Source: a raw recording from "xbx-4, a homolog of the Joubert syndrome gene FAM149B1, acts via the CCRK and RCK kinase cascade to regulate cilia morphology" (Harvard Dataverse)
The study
The authors film GFP-tagged XBX-4 in sensory cilia of live C. elegans, in wild type and in dyf-18 mutants (DYF-18 is the worm's CCRK kinase). The collection covers amphid and AWA cilia in the head and phasmid cilia in the tail, and was made for kymographs and particle velocities. All deposited recordings are included, also those filed as not moving or discarded, so movement should not be assumed.

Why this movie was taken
It is one of several wild-type phasmid recordings. It shows the tail of a live worm in a single focal plane and one channel (488 nm). Grey is XBX-4::GFP, expressed from the xbx-4 promoter (promoter and tag order inferred from the file name). Dendrites and tissue autofluorescence may also appear; no structure is labelled. Field 512 x 512 px, 0.133 µm per pixel (about 68 µm wide); 297 frames, 0.301 s apart, 0 to 89.0 s. No stimulus is recorded; age, immobilisation and orientation are unknown. Contrast is fixed with gamma 0.5, bright spots may clip, and bleaching is uncorrected. The stack was probably motion-aligned, so shifting black borders and whole-image jumps or rotations can be artefacts.

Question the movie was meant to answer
Where is XBX-4::GFP in wild-type phasmid cilia, and does any of it move along them, in which direction and how fast?

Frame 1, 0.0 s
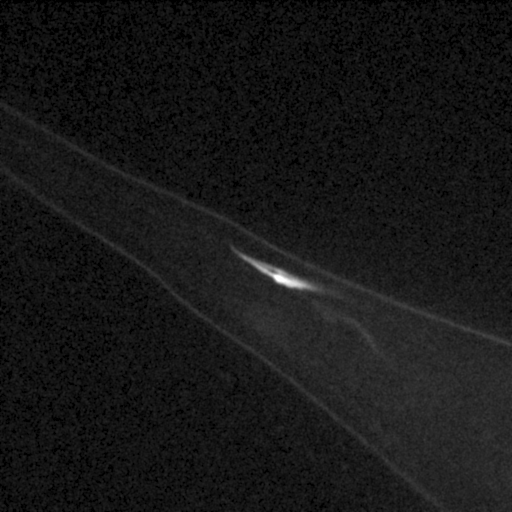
The phasmids are paired chemosensory organs in the worm's tail. On each side, the PHA and PHB neurons send dendrites backward, each ending in a cilium that lies in a channel formed by sheath and socket cells and opens through the cuticle. From other work, kinesin-II and OSM-3 carry intraflagellar transport (IFT) trains outward from the ciliary base, OSM-3 alone drives the distal segment, and dynein-2 brings material back, all at roughly 1 µm/s. The recording asks whether XBX-4 rides these trains, moves otherwise or stays put; the mutant comparison asks whether the kinase DYF-18 matters for that.

Here XBX-4::GFP is strongly concentrated in one phasmid bundle, lying just beneath the body wall and pointing toward the narrowing tail. Two closely apposed strands are partly resolved, probably the PHA and PHB cilia. The signal peaks about 8 µm from the posterior tip, close to the known length of these cilia (PMC11043347), so this peak probably marks the ciliary base region. XBX-4 thins toward the tip and fades forward into what is likely distal dendrite. The faint curved line further forward could be autofluorescent rectal lining or a neighbouring process; PQR, whose dendrite ends in the left phasmid with its cilium in the body cavity (PMC3176756), is one candidate. XBX-4 is therefore ciliary and enriched proximally, but one frame cannot show whether it moves.

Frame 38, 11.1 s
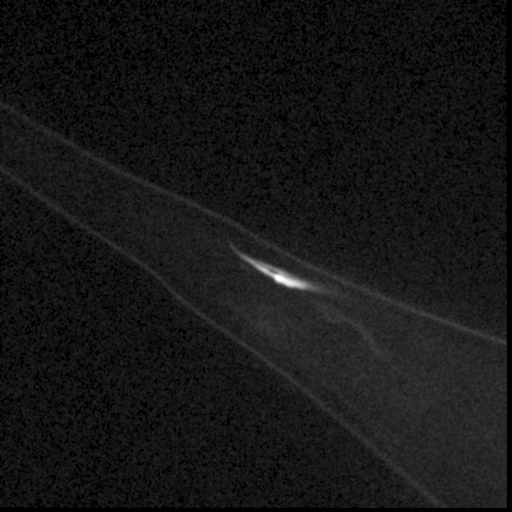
The cilia keep a stable XBX-4 distribution over these 11 s. The strong pool near the presumed base neither empties nor spreads, the two strands still taper toward the tip, and the weak forward extension persists. Turnover may continue within this steady profile, since cargo entering and leaving at matched rates would also hold it constant. XBX-4 could equally be largely anchored or retained near the base.

In the frame-by-frame record there is a first hint of transport. Two faint XBX-4 condensations, starting near 0.6 s and 4.8 s, appear to leave the region just distal to the pool and advance from about 7.5 to 6 µm from the tip at a little under 1 µm/s, the pace of IFT. They barely exceed the noise, so they are probable rather than certain, and no returning XBX-4 stands out. A particle carrying less than about a seventh of the local strand signal would usually be missed, and the partly clipped pool hides any exchange inside it.

The distal end keeps its brightness. The pool and the faint curved line dim only slightly, as bleaching or slow focus drift would do, and the line's identity remains unresolved.

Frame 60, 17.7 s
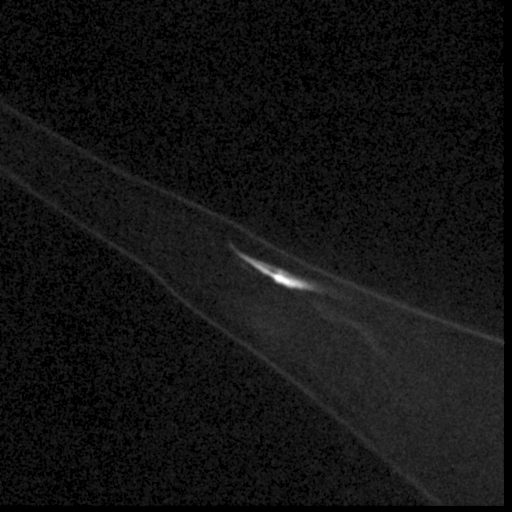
The cilia hold the same XBX-4 pattern: a dominant pool near the presumed base, two tapering strands and no build-up at the tip. By now 17.7 s have passed, about two full trips along an 8 µm cilium at the roughly 1 µm/s known for IFT. Any XBX-4 reaching the tip is therefore probably returned or lost about as fast as it arrives, or the moving fraction is too small to shift the profile. Neither net loading nor net clearance is visible, and the stable pool still fits retention near the base, balanced exchange or both.

No XBX-4 particle can be followed outward or back, even between moments about a second apart, so direction and speed remain open. The basal pool looks slightly less intense at the end, but the body and surroundings dim too, which argues against release of XBX-4. The faint curved line also weakens without changing course, probably from focus or the same dimming, and its identity stays uncertain.

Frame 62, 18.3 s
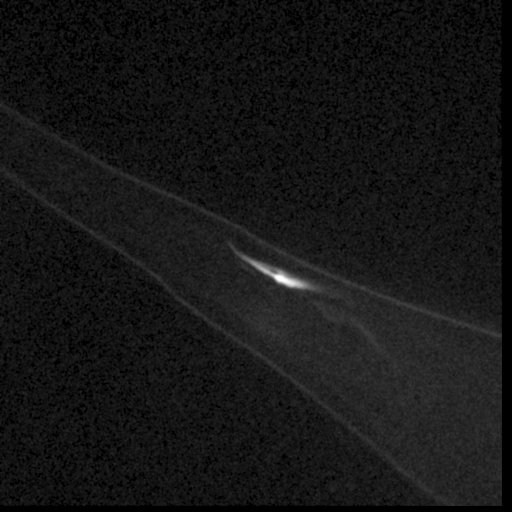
The tail and its cilia hold still over these 0.6 s, and the XBX-4 pattern in the cilia is unchanged. The body wall beside the cilia stays within about 0.2 µm of its place on both sides, and its shallow bend opposite the cilia is a fixed feature of the tail rather than a posture change. The faint curved line also keeps its course and strength; it merely becomes easier to see as the whole image recovers from a brief dimming at 17.7 s. There is therefore no sign of muscle contraction or of soft tissue deforming, and the line's identity is no clearer.

XBX-4 stays concentrated near the presumed ciliary base and tapers toward the tip. An IFT train at roughly 1 µm/s would advance only about 0.6 µm here, and no XBX-4 particle stands out either way, so this interval says little about transport.

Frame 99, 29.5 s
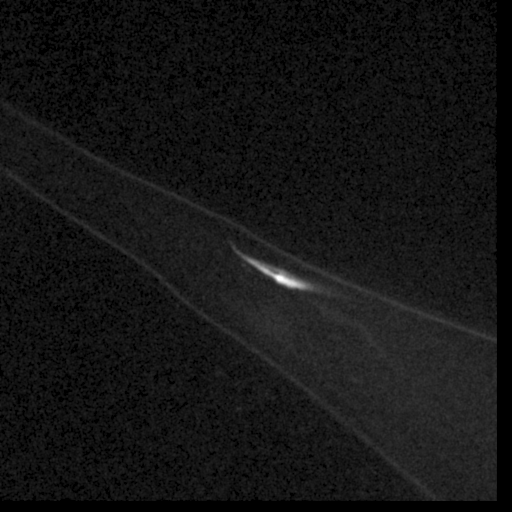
XBX-4 probably travels out along the cilium in this interval, even though the overall arrangement stays steady. A faint condensation of XBX-4 lies about 4.5 µm from the tip near 27 s and advances some 2.4 µm toward it by about 29 s, at roughly 0.9 µm/s. That is the direction and pace of outward IFT. Across the same 11 s, the small fluctuations along both strands also tend to shift tipward at about 1 µm/s, while the body wall and tissue beside the cilia show no such shift. Return movement does not stand out. The pool stays dominant and no XBX-4 builds up at the tip, so what arrives is probably returned, or is too little to change the profile.

The tail does not contract: the walls beside the cilia move by no more than about 0.2 µm. Instead, the pool and the faint curved line fade slowly together, by roughly 15-20%, while the tissue's own glow falls by only about 2%. A slow drift of the focal plane fits this better than bleaching alone or loss of XBX-4, and it also makes the weaker second strand harder to separate.

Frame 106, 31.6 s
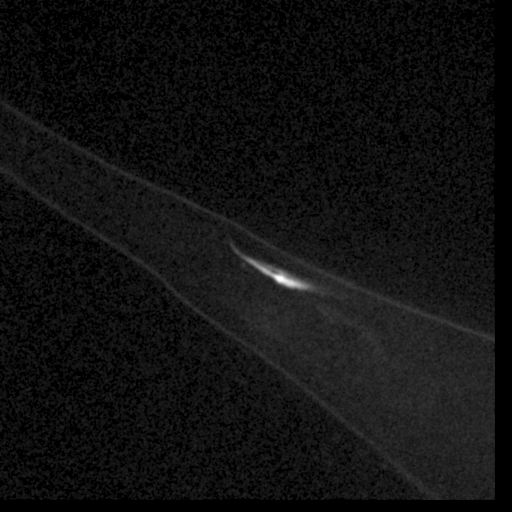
A particle, probably carrying XBX-4, moves along the weak forward extension toward the ciliary base. It lies about 5.5 µm forward of the pool's centre at 29.5 s and advances nearly 1 µm by 31.6 s, about 0.45 µm/s. Its course supports reading the extension as distal dendrite and suggests delivery of XBX-4 from the cell body to the cilium. In other work, vesicles coated with IFT proteins run along these same dendrites toward the cilium, but much faster, averaging 1.7-1.9 µm/s (PMC11970479), so this carrier may be slower, pausing or of another kind.

The cilia themselves show no net redistribution. The pool near the presumed base keeps its place and shape, the taper toward the tip persists, and the weaker strand can still be partly separated beside the main one. Two seconds are too short to judge ciliary transport: at roughly 1 µm/s a train would cover about 2 µm, and a weak one would be lost in the noise.

The final dimming also affects the area outside the worm, so it does not indicate XBX-4 loss.

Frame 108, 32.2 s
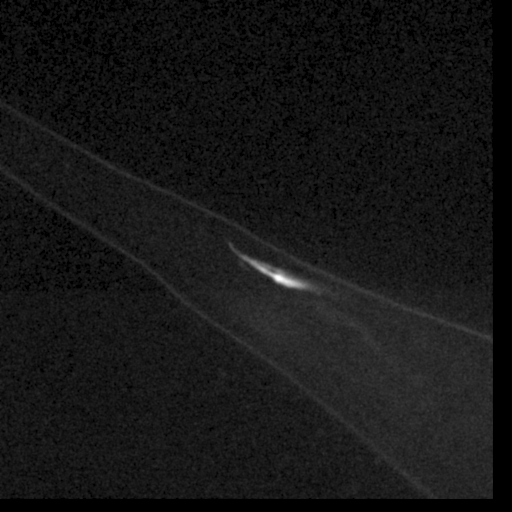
The particle in the dendrite keeps moving toward the ciliary base, gaining another 0.3-0.4 µm in these 0.6 s. It does not turn back or pause visibly, which favours directed transport over diffusion, though so short a stretch cannot settle it.

The cilia hold XBX-4 in the same arrangement: the pool near the presumed base keeps its place and shape, the two strands still taper toward the tip, and the weak forward extension remains. This is too short to test turnover, since an IFT train at roughly 1 µm/s would cover only about 0.6 µm.

The background rises again across the worm and the empty area outside it, with a straight boundary unrelated to anatomy, so this is an imaging fluctuation rather than XBX-4 entering the tissue. Its recovery strengthens the earlier reading that the dimming at 31.6 s was not XBX-4 loss. The faint curved line keeps its course, and its identity is no clearer.

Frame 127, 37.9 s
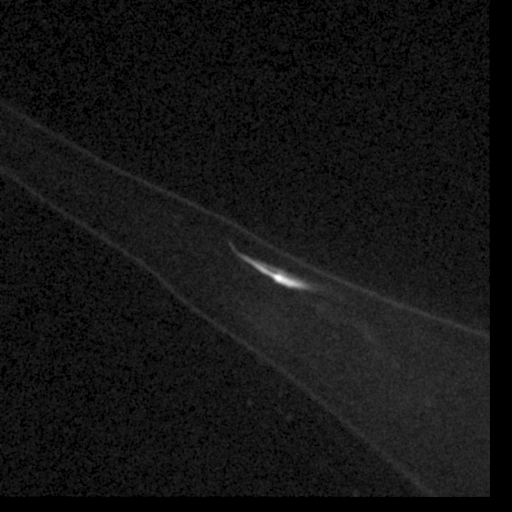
The dendritic particle reaches the cilium's doorstep. It continues toward the ciliary base at about 0.4 µm/s, covers another 2 µm or so, and by about 37.6 s lies at the forward edge of the bright pool, where it can no longer be told apart. Its whole visible run is nearly 4 µm over about 8 s without a reversal. This is best explained by active transport of an XBX-4 carrier along the dendrite, and it gives direct support for some supply from the cell body. In other work, a different ciliary cargo, the channel OCR-2, also moves directionally in the dendrite toward the ciliary base (PMC9300729).

Within the cilia, small XBX-4 fluctuations shift both tipward and back at about 1 µm/s, as bidirectional IFT would produce, though few frames make this evidence modest. The taper persists and no XBX-4 collects at the tip.

The pool does look weaker than at the start, by roughly a third, while tissue autofluorescence has fallen only about 10%. The forward extension and curved line have faded as well, so slow focus drift with some bleaching is likelier than release of XBX-4. The tail shows no clear bending, and the darker surroundings are an imaging fluctuation.

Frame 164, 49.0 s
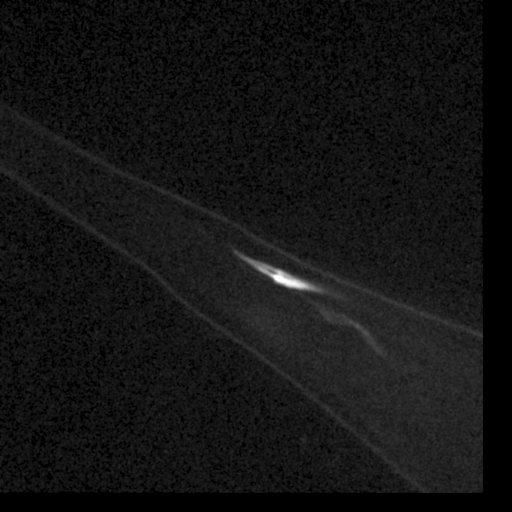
The focal plane jumps relative to the tail in this interval, while XBX-4 keeps its arrangement in the cilia. The change comes in two abrupt steps, a smaller one at about 39.7-40.3 s and a larger one at 45.1-45.4 s, and each holds afterwards. In the second step the pool brightens by more than 40%, the curved line's contrast rises about 2.5-fold, the forward extension lengthens and the two strands separate again, while the fine hooked end of the cilium, roughly its last 1 µm, fades. Tissue glow stays level, so the illumination did not change.

Gain in forward structures with loss at the tip, all within two frames, is far too fast and too widespread for XBX-4 transport. The walls beside the cilia move by only 0.2 µm or less, so a refocus of the microscope is likelier than a bend; a small roll of the tail cannot be excluded.

The line's recovery shows that its fading was mainly a matter of focus. It could still be rectal lining or a neuronal process. The brighter pool is likewise no sign of XBX-4 loading: its earlier dimming largely came from focus too, which means the pool was not depleted. These steps interrupt the record too often to judge movement along the cilia here.

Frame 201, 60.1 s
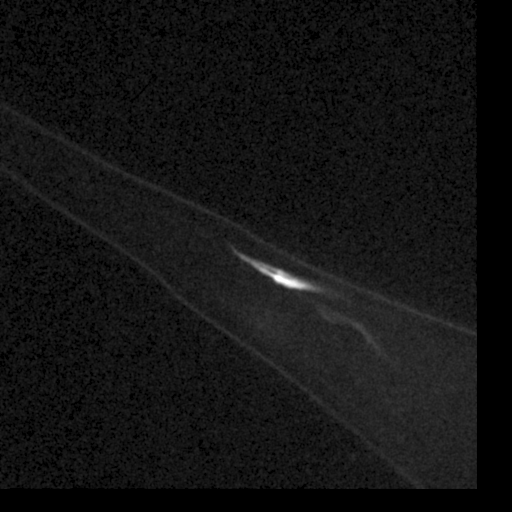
The cilia keep XBX-4 in the same arrangement for another 11 s, with small amounts probably moving along them. Fluctuations along both strands tend to shift toward the tip at about 1 µm/s, more than in the body wall or the tissue beside the cilia; in one strand there is also some return movement. This is the pattern expected if XBX-4 rides IFT in both directions, although no single particle stands clear of the noise. The pool near the presumed base stays dominant and nothing builds up at the tip, so outward and inward flow are roughly matched or both small beside the retained pool.

The fine distal end, which had faded, gradually brightens again by 60.1 s, while the pool, the weak forward extension and the curved line each dim by about 10-20%. This slow, opposite change fits gradual focal drift after the abrupt step at 45 s better than XBX-4 moving into the tip.

After a minute of imaging, the pool shows no loss that focus and bleaching could not explain, so XBX-4 is either held near the base or replaced about as fast as it leaves. Clipping could hide a modest decline.

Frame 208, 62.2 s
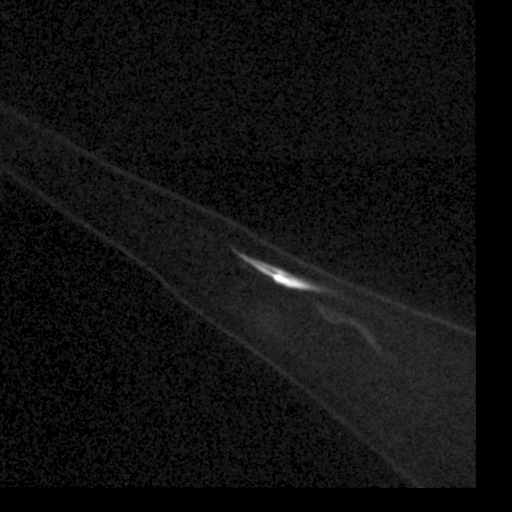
The cilia keep XBX-4 in the same arrangement over these 2.1 s: the pool near the presumed base holds its place and shape, the two strands stay separable beside it, and the fine distal end remains faintly visible. An IFT train at roughly 1 µm/s would advance about 2 µm in all, and no XBX-4 particle stands out either way. This argues only against bright, well-separated trains. One carrying less than about a seventh of the strand's signal would usually be missed, so retention and balanced exchange both remain possible here.

The tail does not flex. The shallow bend in the body wall opposite the cilia is a constant feature of its outline, and the wall beside the cilia stays within about 0.1 µm of its place. The uneven darkening lies mostly outside the worm and does not report XBX-4 loss.

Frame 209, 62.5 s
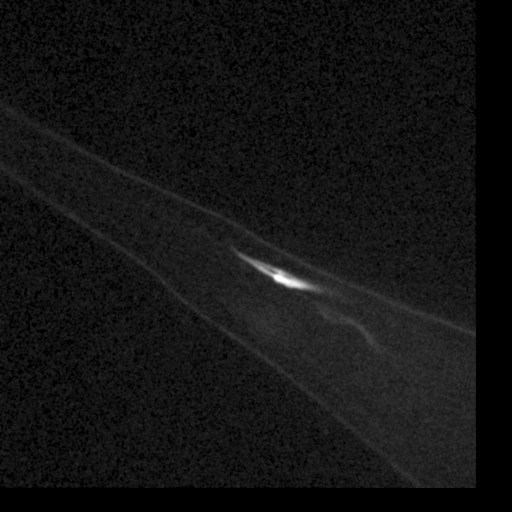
The cilia show no redistribution of XBX-4 over this single 0.3 s step. The pool near the presumed base, the two strands beside it, the fine distal end and the weak forward extension all keep their places. A train at roughly 1 µm/s would move only about 0.3 µm, close to the resolution limit, so the step cannot test transport.

The body wall and the forward curved line also hold their positions, so neither a muscle twitch nor a tail bend is visible. The area outside the worm brightens again, confirming that the preceding darkening was an imaging fluctuation rather than XBX-4 loss.

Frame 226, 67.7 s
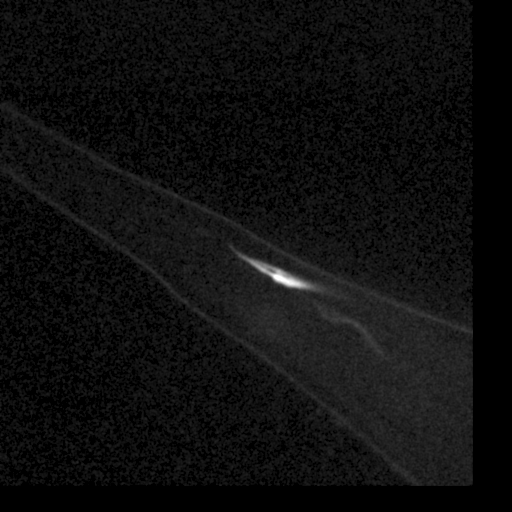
The cilia keep XBX-4 in the same arrangement for another 5.2 s, with the dominant pool near the presumed base and the two strands tapering from it. The fine hooked end keeps its faint signal and nothing accumulates there. An IFT train at roughly 1 µm/s could cover about 5 µm in this time, but the fluctuations along the strands show no preferred direction, so any XBX-4 moving now is too little to detect. Retention near the base and balanced exchange remain equally possible over this stretch.

The pool and the unconnected curved line dim by only about 5%, continuing the slow focal drift seen since the step at 45 s. The final darkening lies mostly outside the worm and does not report XBX-4 loss.

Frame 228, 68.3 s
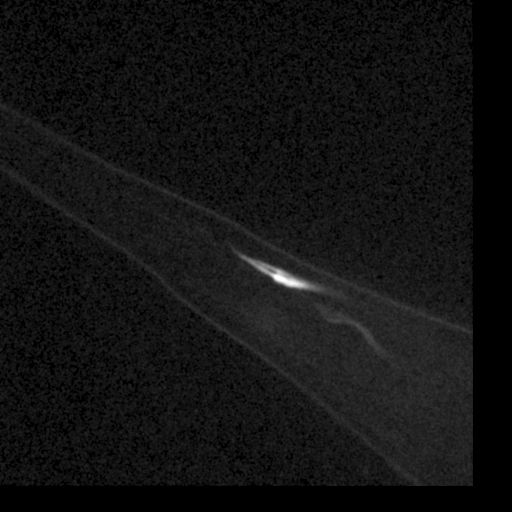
The focal plane probably shifts again relative to the tail, while the cilia keep their XBX-4 pool in place near the presumed base. The fine hooked end is still visible at 68.0 s but fades by 68.3 s. In the same single 0.3 s step, the weak forward extension becomes easier to trace and the unconnected curved line sharpens. This is a smaller version of the step at 45 s: the distal end loses signal as forward structures gain it. XBX-4 returning from tip to base would not sharpen the separate line, and at roughly 1 µm/s it would cover only about 0.3 µm in that step. The body wall beside the cilia hardly moves, so a refocus is likelier than a bend or roll of the tail.

No XBX-4 particle can be followed either way, so this step adds nothing on transport. The brighter surroundings outside the worm are again an imaging fluctuation, not new XBX-4.

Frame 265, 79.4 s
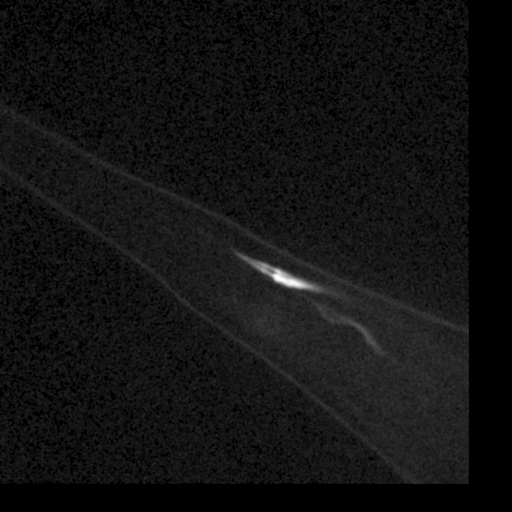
The focal plane settles within the first 0.3 s, and the cilia then hold XBX-4 in a steady arrangement for the next 11 s. By 68.6 s the curved structure's contrast has risen by more than a third and the forward extension by about 30%, while the distal half of the cilium has lost about a sixth of its signal; these levels then hold. Such a step changes what is in focus, not where XBX-4 is. The pool near the presumed base stays dominant and the tip shows no XBX-4 build-up.

Within this steady view, outward movement does not stand out. Faint fluctuations in the main strand instead tend to shift from tip toward base at about 1 µm/s, with two possible runs near 71 and 72.5 s. That is what dynein-driven return would look like, but the signal is only slightly above noise, so it remains probable at best. Anchoring near the base and balanced exchange both still fit the bulk of the protein.

The curved structure, now narrower and better defined, can be traced closer to the cilia, but the weak forward extension follows a separate course. It is therefore not evidently the dendrite of these same cilia; rectal lining or another process, such as the PQR dendrite, remains possible.

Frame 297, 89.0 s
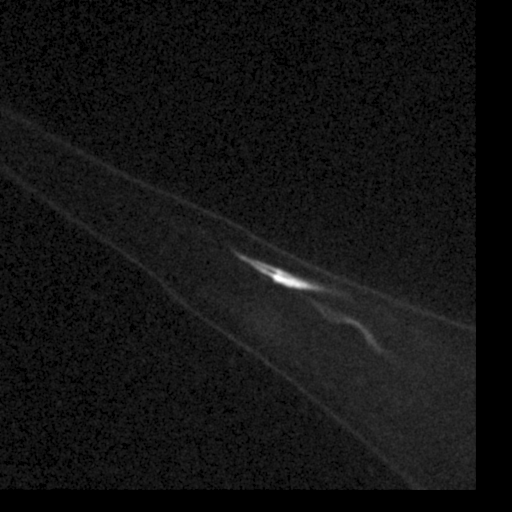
XBX-4 moves outward along the cilium in these last 9.6 s, while the overall arrangement ends much as it began. A small XBX-4 condensation lies between 5 and 6 µm from the tip at 83.0 s and runs about 2.3 µm toward it by 86.0 s, at 0.8-1.0 µm/s. Fluctuations along the main strand shift the same way, at about 1 µm/s, more strongly than in any earlier stretch. Direction and speed match outward IFT, with XBX-4 as the likely passenger. The pool stays dominant and the tip shows no build-up, so delivery is either small or balanced by return.

The weak forward extension varies a little between moments, which focus explains better than XBX-4 moving into the dendrite. The curved structure holds its bends and position, and its identity remains unresolved.

Across 89 s, most XBX-4 stays near the base of the wild-type phasmid cilia, and a small fraction moves: outward at about 1.0 µm/s, with weaker evidence for return at a similar speed, and one probable carrier moving down the dendrite. The steady profile thus hides transport. How much of the basal pool takes part is not shown, because it is partly clipped and no movement could be resolved inside it.

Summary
The PHA and PHB neurons sense chemicals through cilia at the ends of their tail dendrites. From other work, kinesin-II and OSM-3 carry IFT trains outward from the ciliary base and dynein-2 returns material, at roughly 1 µm/s. Here XBX-4 is concentrated in one bundle, peaking about 8 µm from its posterior tip, probably near the ciliary base. Two strands, probably PHA and PHB, taper posteriorly, and weak signal continues forward, probably into distal dendrite. This arrangement held for 89 s with no build-up at the tip. Within it, a small part of the XBX-4 moved: tipward along the cilia at about 1 µm/s, more weakly back, and once as a particle in the dendrite travelling nearly 4 µm toward the ciliary base (29.2-37.6 s, about 0.45 µm/s). Retention of most of the protein with continuous exchange of the rest would maintain the profile.

The largest visible changes were focal. The image faded slowly for 39 s, then sharpened abruptly at 39.7-40.3, 45.1-45.4 and 68.0-68.6 s; forward structures and the pool gained while the hooked tip faded. The body wall beside the cilia moved by 0.2 µm or less, so refocusing is likelier than bending of the tail, and XBX-4 was not redistributed.

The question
The movie answers most of the question. XBX-4::GFP lies in the phasmid cilia, strongest proximally and weaker toward the tip; 0.0, 49.0 and 89.0 s show this best. The base itself is unmarked, so its position is inferred. Some of it moves. Compared over every frame, fluctuations in both strands shift tipward at 1.0 µm/s, which the body wall and tissue beside the cilia do not show. Individual condensations can be followed near 27-29 s and 83-86 s, each for about 2.3 µm at 0.8-1.0 µm/s. Another wild-type recording, apparently of the same tail, gives the same outward speed. Return at about 1 µm/s is weaker evidence, and its speed is poorly fixed. The direction and speed fit IFT, but no IFT protein was imaged alongside. The share of XBX-4 that moves is unknown: the pool is partly clipped, and single particles below about 15% of strand signal would usually be missed.

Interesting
1. The two strands appear unequal, and the pool has a blunt posterior shoulder beside a narrow gap (0.0, 49.0, 89.0 s). PHA and PHB may carry different amounts of XBX-4, or their bases may be staggered. Confidence is low to moderate, since focus changes their separation. Test: z-stacks with a neuron-specific marker and a transition-zone marker such as MKS-5.

2. XBX-4 extends about 4 µm forward of its peak before becoming weak, longer than the roughly 1 µm periciliary compartment (PMC11043347), and a particle moved into this region from the dendrite. It could be a dendritic reserve fed from the cell body, or the peak may lie inside the cilium. The particle was slower than the 1.7-1.9 µm/s reported for IFT-coated dendritic vesicles (PMC11970479). The extension and the run are clear, their meaning uncertain. Test: the same transition-zone marker, photobleaching of the pool, and two-colour imaging with an IFT-B protein.

3. The curved structure follows a separate course from the forward extension and sharpens only with focus. It could be autofluorescent rectal lining or the PQR neuron's dendrite, which ends in the left phasmid (PMC3176756); a similar process lies beside only one of the two bundles in another wild-type recording. Confidence in its identity is low. Test: image non-transgenic worms and add a PQR marker such as gcy-36.

